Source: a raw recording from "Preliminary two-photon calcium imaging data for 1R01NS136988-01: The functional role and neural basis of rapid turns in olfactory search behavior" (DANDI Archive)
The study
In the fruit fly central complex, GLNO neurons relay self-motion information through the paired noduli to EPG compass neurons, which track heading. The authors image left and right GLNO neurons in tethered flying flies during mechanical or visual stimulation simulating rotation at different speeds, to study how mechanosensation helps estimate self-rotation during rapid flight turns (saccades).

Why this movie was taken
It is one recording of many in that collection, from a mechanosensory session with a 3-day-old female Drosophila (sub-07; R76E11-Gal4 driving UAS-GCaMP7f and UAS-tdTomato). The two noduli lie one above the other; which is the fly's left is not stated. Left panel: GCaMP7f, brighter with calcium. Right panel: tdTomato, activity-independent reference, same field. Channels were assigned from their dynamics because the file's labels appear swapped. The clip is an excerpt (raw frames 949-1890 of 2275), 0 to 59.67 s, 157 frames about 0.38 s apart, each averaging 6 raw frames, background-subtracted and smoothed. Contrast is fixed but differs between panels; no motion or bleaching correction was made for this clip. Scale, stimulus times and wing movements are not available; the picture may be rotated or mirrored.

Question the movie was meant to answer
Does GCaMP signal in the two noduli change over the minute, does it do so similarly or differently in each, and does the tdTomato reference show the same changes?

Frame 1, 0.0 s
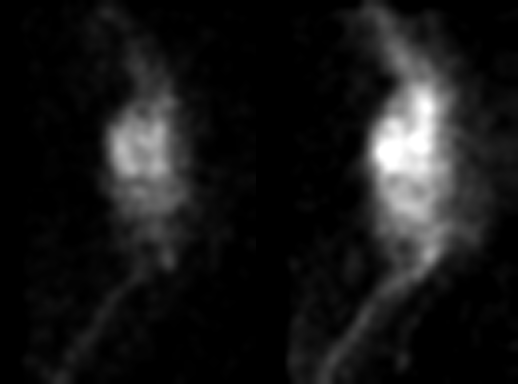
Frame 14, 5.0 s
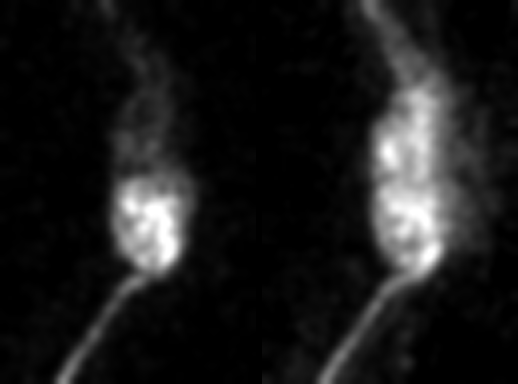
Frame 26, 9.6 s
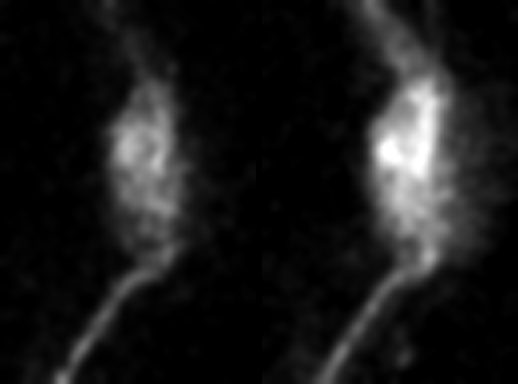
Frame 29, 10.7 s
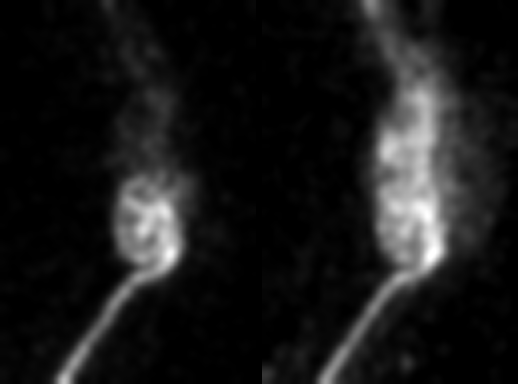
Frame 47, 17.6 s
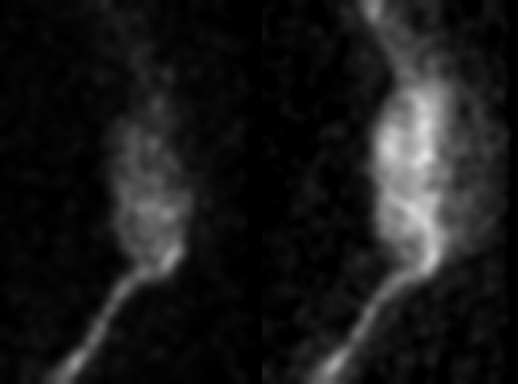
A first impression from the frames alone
The two GLNO populations trade calcium in a seesaw, with a strong lean toward the lower side. Seen: one nodulus usually rises as the other falls (5.0, 9.6, 10.7, 38.3, 51.6 s), and the lower side leads for about 70% of the clip even though both reach a similar multiple of their own floor (notes). Known: connectome work shows GLNO contacting PEN neurons, which shift the heading bump, so a left-right difference could carry turn direction. Inference: opposite-signed drive, with a temporary turning bias or a one-sided stimulus producing the lean. Shared arousal alone would not produce the seesaw.

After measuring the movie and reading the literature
Left and right turn-signal neurons alternate in flight
In six of six recordings from five tethered flies, calcium in the two noduli (paired brain regions receiving self-rotation signals) tends to rise on one side as it falls on the other; the reported lean toward the lower side is mostly a brightness difference and does not recur in a second clip of the same fly.

What cannot be tested comes first: without stimulus or wing records, nothing here links this signal to turning, and no resting fly was available.

GLNO neurons carry self-rotation information into the noduli, where they contact the PEN neurons that shift the fly's heading signal (PMC9477501). If each side prefers one turn direction, the noduli should alternate. They do, in 6 of 6 movies from five flies (r = -0.49 to -0.70), while mismatched movie pairs average -0.02, though individual pairs range from -0.32 to 0.66. In this movie r is -0.52 and opposition is strongest at zero lag. Across all six, registration, shifted boxes and cross-talk subtraction leave it in place, and it holds in 18 of 18 thirds of clips. Removing motion statistically weakened it in two movies but left -0.46 or stronger. In the main movie each entering neurite brightens with its own nodulus.

The alternation is imperfect. About 30% of large lower-side steps are not opposed, both sides rise at 38.2 s, and while joint activity above half of range is rare (0 of 150 frames), above a quarter of range it is only about halved (16 frames against 35 expected).

The tdTomato panel seesaws too, in proportion to same-side GCaMP (R2 0.81 and 0.96). Bleed-through of green light is the simplest inference; red here is not an independent reference.

The lean is weaker than reported. The lower side is brighter in about 70% of frames, but its resting level is higher (178 against 103 units). Scaled, it leads in 57-60%, with an interval of 0.46-0.70. The same fly's other clip gives 0.45, and sub-22 leans the other way. Clipped lower peaks mean a small lean is not excluded, but a one-minute excerpt cannot establish a turning bias.

Averaging six raw frames and smoothing blur time and space but would not make one side fall as the other rises; excerpting could produce a lean. Shared arousal alone is excluded. No fixed shared stimulus schedule was found; one same-fly match (r = 0.70) does not survive correction.

PEN neurons were reported in 2017 to 'flip-flop' between the noduli as walking flies turn (PMC5440168), and PMC11703117 cites GLNO as the source of rotational velocity (the cited preprint was not read). The dataset record states no result. Left as new is only the same pattern in GLNO neurons during tethered flight, with its cause untested. Alignment to wing and stimulus records would settle the driver.

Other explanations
1. Focus (Z) movement tilting between noduli. For: no motion correction; red also seesaws; motion partial r weakened in two movies; sub-22 moved most (SD 1.6 and 3.4 px). Z itself cannot be measured. Against: 3-6 fold changes while red varies less and linearly with GCaMP; neurites follow their own side; registration changes nothing. About 3%.
2. Endogenous alternation by mutual inhibition, not tied to turns. For: reduced overlap; midline-crossing LAL neurons with flip-flop function in silkmoth are mentioned in PMC9477501. No pixel test exists without wing and stimulus data. About 12%, and it could coexist with the best explanation.
3. Fixed shared stimulus schedule. Left-right differences do not match at equal raw frame (same-fly pair r = -0.01, n = 104 frames). The best free-lag match of that pair, r = 0.70, p = 0.01, speaks for some repeated sequence but does not survive 15 comparisons. Randomised stimuli not excluded.
4. Real turning bias or one-sided stimulus behind the lean. For: raw lead 70% and clipping understates the lower side. Against: scaled interval includes none; the same fly's other clip does not lean that way. About 20%.
5. Shared arousal alone. Rejected in 6 of 6: it predicts positive correlation; difference variance is 2.9-5.2 times sum variance. A shared part beneath is not excluded.

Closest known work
PMC5440168 (Turner-Evans et al. 2017), nearest paper opened, passages read: PEN calcium shows 'an apparent flip-flopping of activity between the two noduli' in walking flies, and the difference correlates with angular velocity (R = 0.65 +/- 0.14, 10 flies; Fig 2C-D by caption, not viewed). Same: paired noduli, alternation. Different: PEN not GLNO, walking in the dark not tethered flight, behaviour measured. Left as new: only the GLNO cell type and flight, without any behavioural link.
PMC11703117 (locust model 2024), passages opened: says GLNO neurons give rotational velocity to PEN, mainly motor and alternatively visual, citing Hulse et al. 2023 bioRxiv ('A rotational velocity estimate constructed through visuomotor competition updates the fly's neural compass'). That preprint was not found in searches and not read; it may already show GLNO left-right opposition.
PMC9477501 (Hulse et al. 2021 connectome), passages opened: 4 GLNO cells; GLNO inputs PEN. No GLNO activity found in the passages read.
PMC6283239 (Wolff & Rubin 2018), one passage opened: NO1 neuron from R76E11 with gall and LAL input arbors and nodulus output.

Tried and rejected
In-plane motion, box placement, cross-talk, noisy frames and background as causes of the seesaw: not supported in any of six movies (noisy frames seen). Red as an independent control: rejected, because it follows same-side GCaMP; red fit residuals of the two sides still correlate in some movies (0.60 in sub-03, 0.29 in sub-29), so some shared change, unexplained, is left. A regular stimulus rhythm: the main movie has spread peaks (20, 3.2, 15, 8.6 s for the lower side). Common stimulus schedule: no consistent match. Lean as a stable property of fly or preparation: not supported. One line of a check (a red-normalised lean) failed on a missing key and was not rerun; nothing rests on it.

